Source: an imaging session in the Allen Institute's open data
# Familiar images hold VIP interneurons down, and their response to a missing image grows within the hour

For an hour, a mouse watched pictures it knew well, and eight VIP interneurons in its primary visual cortex were mostly quiet. Then the pictures stopped. The mouse had been running, pausing to lick and running again every few seconds, and it kept up this routine for two more minutes in front of a blank grey screen. Yet the cells became more than six times as active.

That accident helps to separate what these cells owe to vision from what they owe to behaviour. Running raised their activity, and the images held it down. The hold depended on which picture was showing, and the cells escaped from it most slowly early on. For the first 20 minutes they gave only a weak version of their well-known response to a missing image. Later, that response was four to six times larger.

## The cells and the experiment

VIP cells are inhibitory neurons named for the vasoactive intestinal peptide they make. Other work has shown that they inhibit somatostatin (SST) interneurons, which in turn inhibit the excitatory pyramidal cells. Active VIP cells can therefore lift inhibition from the local circuit. SST cells inhibit VIP cells in return, and the two types favour opposite conditions. VIP cells prefer faint or small stimuli, and SST cells strong or large ones (Millman et al., 2020; Dipoppa et al., 2018).

This Allen Institute session followed VIP cells 175 µm deep, in layer 2/3, across a field of about 350 by 400 µm. The cells made the calcium indicator GCaMP6f and were imaged 31 times a second. Activity is given as the percentage rise in fluorescence above rest (ΔF/F), averaged over the eight cells unless stated otherwise. Differences between two such values are given in points. The brightest cell supplies about 40% of the average, and ratios are approximate.

The mouse, a male of 171 days, could run freely on a disc. One of eight natural images flashed for a quarter of a second, followed by half a second of grey, and repeated until it was replaced by another. Licking just after a change earned water. Of 4,800 scheduled flashes, 147 were omitted. Five minutes of grey screen came before and after the task, and a short film, shown ten times, ended the session. The mouse had seen these images in 25 earlier sessions but had met omissions in only one.

It seemed to work mostly by the clock. It began a bout of licking every 3.7 s (median), and premature licks cut short 873 of 976 trials. It licked in time for 57 of 85 real changes, but also for 8 of 13 sham changes and for half of the ordinary repeats that came after a similar wait. These are therefore the cells of an active, persistent animal that did only modestly better than timing alone would allow.

## 1. The image stream cuts VIP activity to about a quarter

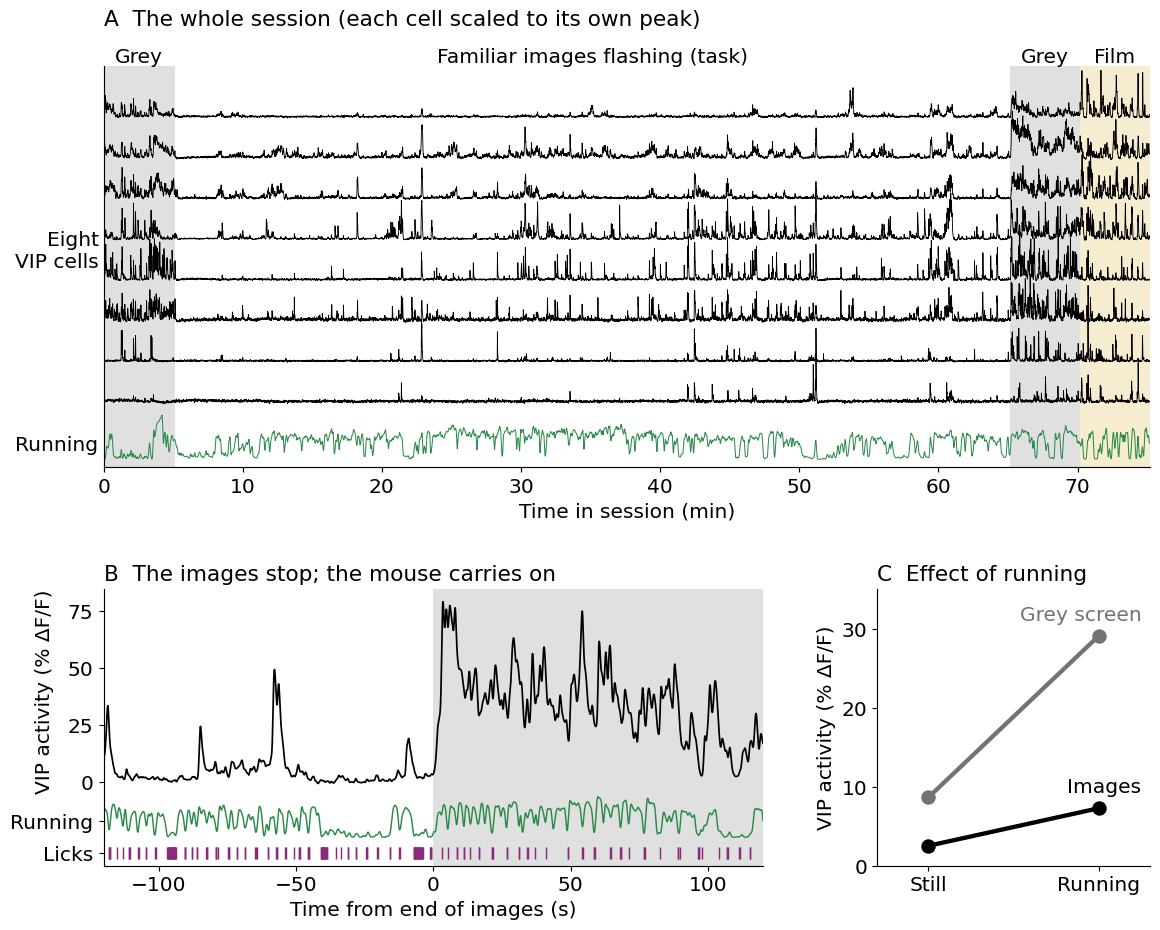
The cells averaged 15% on the opening grey screen, 6% during the task and 27% on the closing grey screen. All eight were more active on grey than in the task, by factors of 1.5 to 5.3, with a median of about four. Because activity fell and then returned, fading of the indicator cannot explain it.

The end of the task is the most direct comparison. The mouse made 34 bouts of licks in the last two minutes of images and 27 shorter, unrewarded ones in the first two minutes of grey, while VIP activity went from 5% to 34%. The mouse ran more on grey, but counting only moments of running, activity still went from 6.5% to 39%. At similar running speed and pupil size, the closing grey screen gave 32% against 12% in the task, and the opening one 23% against 5%.

Compared with sustained stillness, running roughly tripled activity in both settings: from 8.7% to 29% on grey, and from 2.5% to 7.3% among the images. The two quietest cells gained little. The images thus scaled down the effect of running without abolishing it. On average, the cells of a running mouse watching familiar pictures were no more active than those of a still mouse watching nothing.

A likely mechanism is that large, contrast-rich images recruit SST cells, which inhibit the VIP cells. No SST cells were recorded, so this is an inference from other work. Familiarity probably matters too, since novel images excite VIP cells in this task (Garrett et al., 2020). Visual stimulation as such was not enough. The film left average activity at 17%, with three cells below a third of their closing grey level and two at or above it.

## 2. Each picture sets its own level

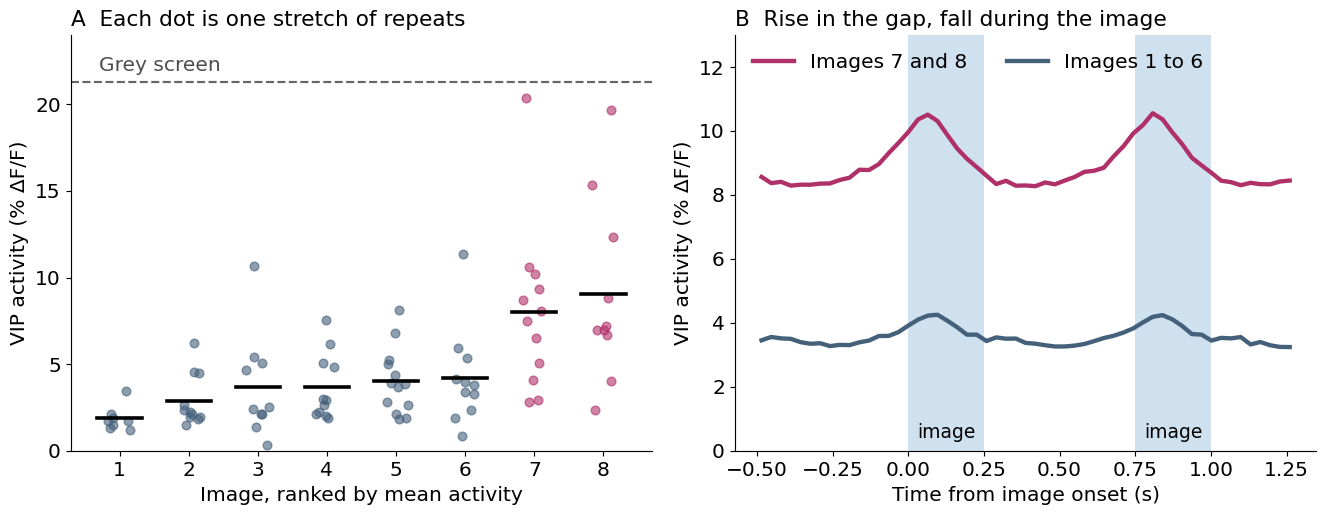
An image typically repeated for half a minute, and the cells settled at a level that depended on which image it was. Across 86 such stretches, leaving out the seconds around rewards and omissions, the most suppressive image held them at 1.9%. The two most permissive allowed 8.0% and 9.0%. Even these averages were far below the 21% on grey.

Image identity accounted for 42% of the variation in how the stretches ranked, against 8% with shuffled labels. The levels found in the first half of the task predicted those in the second (correlation 0.92 across the eight images). Running speed and pupil size did not differ reliably between images, and six of the eight cells still distinguished the images after allowing for running, pupil, licking and elapsed time. The brightest cell exaggerated the range, but the other seven still spanned 1.5% to 4.9%.

The cells largely agreed with one another. Seven were least active with the same picture, and seven were most active with one of the two permissive pictures.

Their timing shows that this was not an ordinary visual preference. Even with the permissive pictures, activity climbed during the last quarter second of grey, peaked less than 0.1 s after the image appeared, and then fell. The pictures seem to differ mainly in how much they let the cells recover between flashes. There were small exceptions: two cells rose by 1 to 2 points during one particular image.

A plausible guess is that each picture places a different amount of contrast on this patch of cortex and so recruits a different amount of shared inhibition. The pictures themselves were not available to test this. Whatever its cause, the standing level of VIP activity carried information about the scene as well as about the animal's state.

## 3. The response to a missing image takes some 20 minutes to grow large

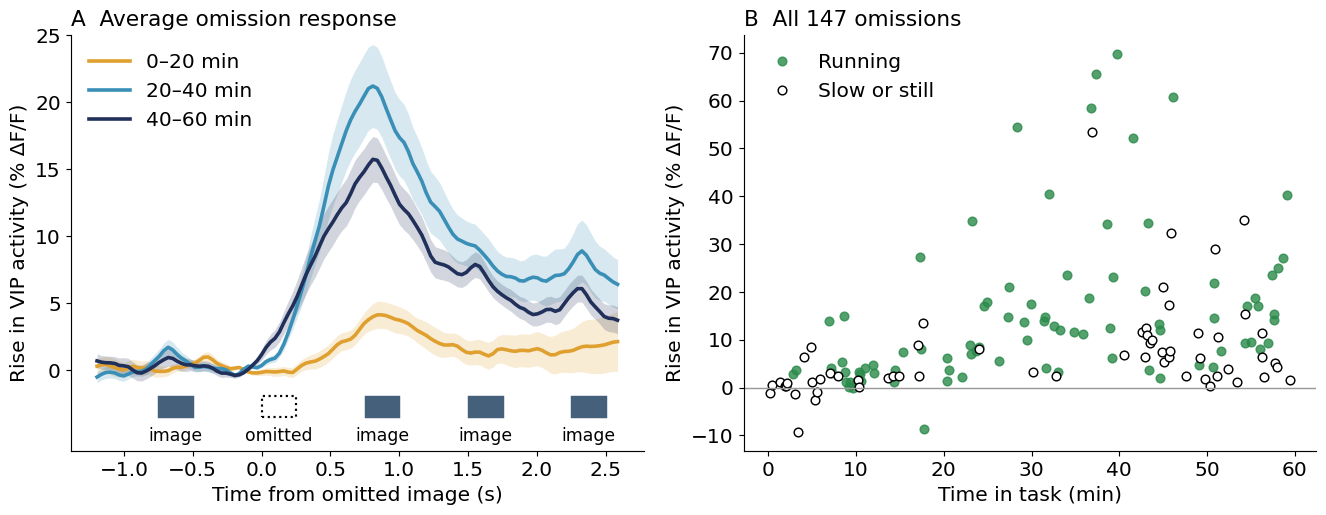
With familiar images, VIP cells are known to ramp up between flashes and to ramp further when a flash is omitted (Garrett et al., 2020). Seven cells clearly did the first, and all eight the second. After an omission they reached half of their peak at 0.40 s and peaked at 0.81 s, just after the next image arrived to cut them off.

The session average hides a large change. The omission response was 3.2 points in the first 20 minutes, 18.9 in the second and 13.8 in the third. Early on, only 18% of omissions produced a rise larger than that seen on 95% of ordinary flashes. In the later periods 80% and 74% did. Every cell responded more in both later periods than in the first, although a steady trend across the whole hour was reliable in only four. One cell went from 1.3 points to 32. Responses also remained very uneven, with the largest 15 supplying 40% of the total.

Running helped: late in the task, omissions gave 19 points in a running mouse and 11 in a nearly still one. It did not explain the growth. At similar speed and pupil size, 18 omissions from the first period averaged 4.4 points and 18 from the second averaged 19.7 (p = 0.0006). Nor were the cells simply harder to see at first. Their resting brightness above the surrounding tissue changed by about a fifth at most, and the cell whose response grew most steeply had already produced signals above 100% on the opening grey screen.

Since omissions were nearly new to this mouse, it is tempting to think the circuit was learning about them. However, the ordinary ramp between flashes grew as well, from 0.2 points to 1.5 and then 1.3. The simpler reading is that the cells came to escape faster from every image, whether or not the next one arrived. The omission response reached half of its peak at 0.58 s in the first period and 0.38 s afterwards. Overall suppression changed little: task activity was 0.31 of the neighbouring grey-screen level in the first period and 0.28 in the last (0.27 and 0.35 during running).

Inhibition may become briefer over a thousand or more flashes, or a modulatory drive may strengthen. The higher activity on the closing grey screen cannot decide this: the mouse then ran twice as much, with a 40% wider pupil. Electrical recordings in this task have also found omission-related firing to grow through a session (Nitzan and Buzsáki, 2025).

## 4. Omissions release the cells but do not predict the mouse's next lick

In the last 40 minutes, the average omission brought the cells to a peak of 24%, close to the 27% they sustained on the closing grey screen. But three slow cells (section 6) reached only about half of their grey-screen level, while the other five roughly matched or exceeded theirs. Much of what looks like surprise could be a return towards the level without pictures. The response was also somewhat larger after the more permissive pictures, as expected if the cells were recovering from the preceding flash.

Simple recovery may not be the whole story. The cells were still climbing when the next image interrupted them. When the images stopped for good, they overshot to 63% between 2 and 10 s, then declined to 23% after the second minute. The mouse set off running just as the overshoot began, although three later starts gave only 19% to 30%. A rebound from inhibition could supply the excess, and so could a signal that an expected event is overdue. With a single flash rhythm and a single ending, the session cannot separate the two.

Omissions did affect the mouse. When it was not already licking, it tended to hold back during the gap and then licked at half of the images that followed, against 22% of ordinary repeats. But the VIP response was about the same whether it then licked or not (13.9 against 11.4 points, p = 0.5). This tendency to lick was already present in the first 20 minutes (44% against 22%), when the cells responded weakly. A large response in these particular cells was evidently not needed for the gap to alter behaviour.

## 5. The cells go quiet when the mouse stops, even for water

The mouse's routine left a small, regular mark on the cells. It usually braked from about 12 cm/s to less than 3 cm/s to lick. Across 602 unrewarded bouts, VIP activity dipped from 5.8% to 4.4%, reaching its minimum about 0.35 s after the minimum in speed. Seven of the eight cells dipped, the two quietest so slightly that brain movement during braking could account for it. When the mouse was already still, licking brought no dip, although there was then little activity left to lose.

Reward produced no visible burst. On the 57 rewarded changes, activity did not rise in the first 0.6 s, and it then fell from 5.8% to 1.9% while the mouse stood and drank. That is near the 2.7% seen during stillness at other times in the task. Activity recovered over about seven seconds as running resumed. After missed changes, when the mouse soon ran on, there was no comparable fall (6.8% to 6.2%). Activity before a change did not distinguish hits from misses.

This contrasts with the cortex-wide activation of VIP cells by reward that has been reported during the initial learning of an auditory task (Szadai et al., 2022). Here the simplest account is that stopping withdraws the drive that accompanies running. A reward signal may have faded with long training, or it may have been hidden by the stop and the continuing images.

## 6. Three cells sustain their activity and five burst

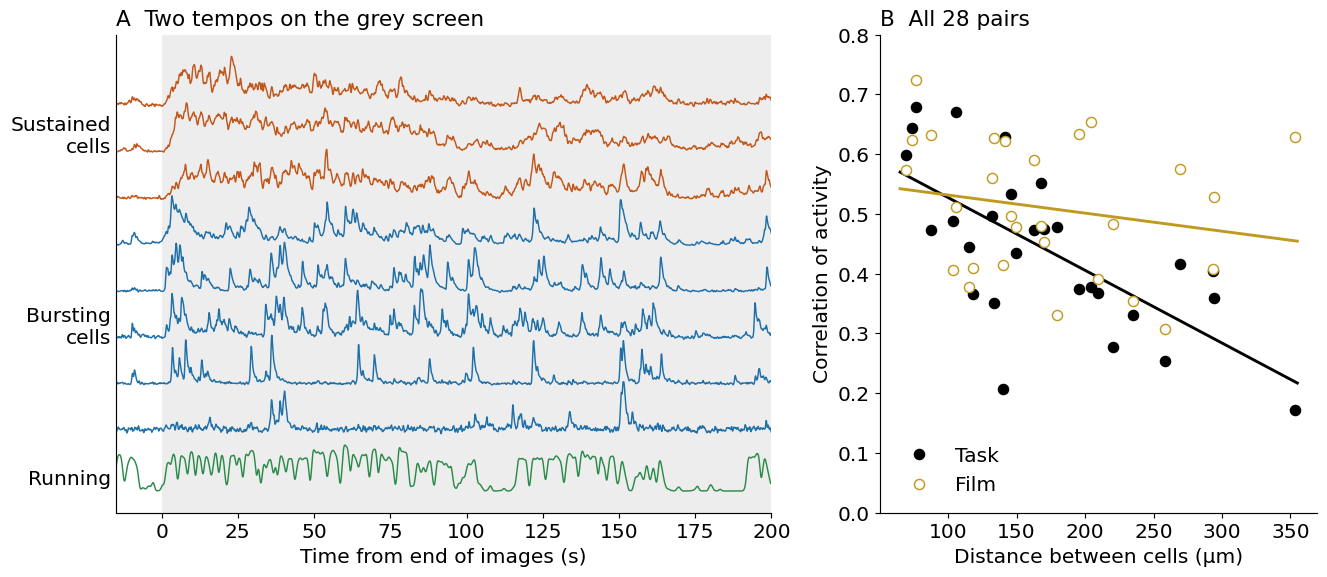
Released from the images, the cells showed two tempos. Three held long plateaus, and five were active in brief bursts. On the grey screens, the resemblance of a cell's activity to its own recent past halved in 2.4 to 11 s for the sustained cells and in 1.6 s or less for the bursting cells. The same three cells were the slowest before, during and after the task.

A sluggish indicator is an unlikely cause, because both kinds halved their signal in 0.4 to 0.6 s when an image ended an omission response.

The sustained cells moved together. On the closing grey screen their mutual correlation was 0.69, against 0.30 with the other cells, and they followed running more closely (correlations of 0.45 to 0.57, against 0.04 to 0.35). The bursting cells formed a much looser set, with a mutual correlation of 0.38. The division blurred on the opening grey screen, where two bursting cells tracked the sustained ones (about 0.6) and followed running better than one of them.

The two kinds also differed slightly in timing. After an omission, the bursting cells reached half of their peak at 0.38 s and the sustained cells at 0.49 s. The lag is uncertain, with a 95% interval of 0.03 to 0.19 s. No finer cell-by-cell order repeated between separate sets of omissions, and spontaneous fluctuations showed no such lag.

One guess is that these are two VIP subtypes, one reporting the continuing state of the animal and the other marking brief events. With eight cells, and groups drawn after seeing their activity, they could equally be the ends of a continuum.

## 7. Neighbours share more than distant cells

During the task all 28 pairs of cells were positively correlated, with a mean of 0.44, and a single common pattern carried 52% of the variation. Removing the average effects of images, omissions, running, licking, pupil size and brain movement still left a mean correlation of 0.41.

Sharing declined with distance. Pairs closer than 125 µm had a correlation of 0.55, and pairs more than 200 µm apart had 0.33. The rank correlation with distance was −0.65, which shuffled cell positions matched about once in a thousand times. It held in both halves of the task, on the closing grey screen and with any one cell left out. Spill of light is an unlikely source, since the closest cells were 69 µm apart and subtracting all of the surrounding glow left the relation unchanged.

The gradient was not universal. It was weak on the opening grey screen (−0.37) and unreliable during the film (−0.21), when distant cells were almost as correlated as near ones. Part of it also arose because the centrally placed cells were well coupled to all the others. Allowing for that reduced it to about −0.46. The three sustained cells also lay on one side of the field, and allowing for tempo as well left an unreliable −0.26.

VIP cells in upper layers are known to have narrow, vertically running axons, to receive input from nearby pyramidal cells and to be electrically coupled to one another (reviewed by Apicella and Marchionni, 2022). Shared local input or direct coupling could each produce this pattern. A broad VIP signal may be overlaid by local fluctuations on a scale of one or two hundred micrometres.

## What this suggests about the circuit

In this one mouse, VIP activity behaved like a drive linked to running, scaled down by the picture on the screen and allowed to recover in the gaps. Neither a rewarded change nor the reward itself visibly excited the cells. The speed of their recovery changed markedly within an hour, in an animal that had known the pictures for 25 sessions.

If these cells act on SST cells as they do in other experiments, they would lift inhibition most when the animal is moving and the visual input is weak or absent, and would restore it when a strong familiar image arrives. That consequence was not measured here. What the session does show is that the size of the VIP omission response is not a fixed property of a trained circuit: the same cells gave very different answers at minute 10 and at minute 35.

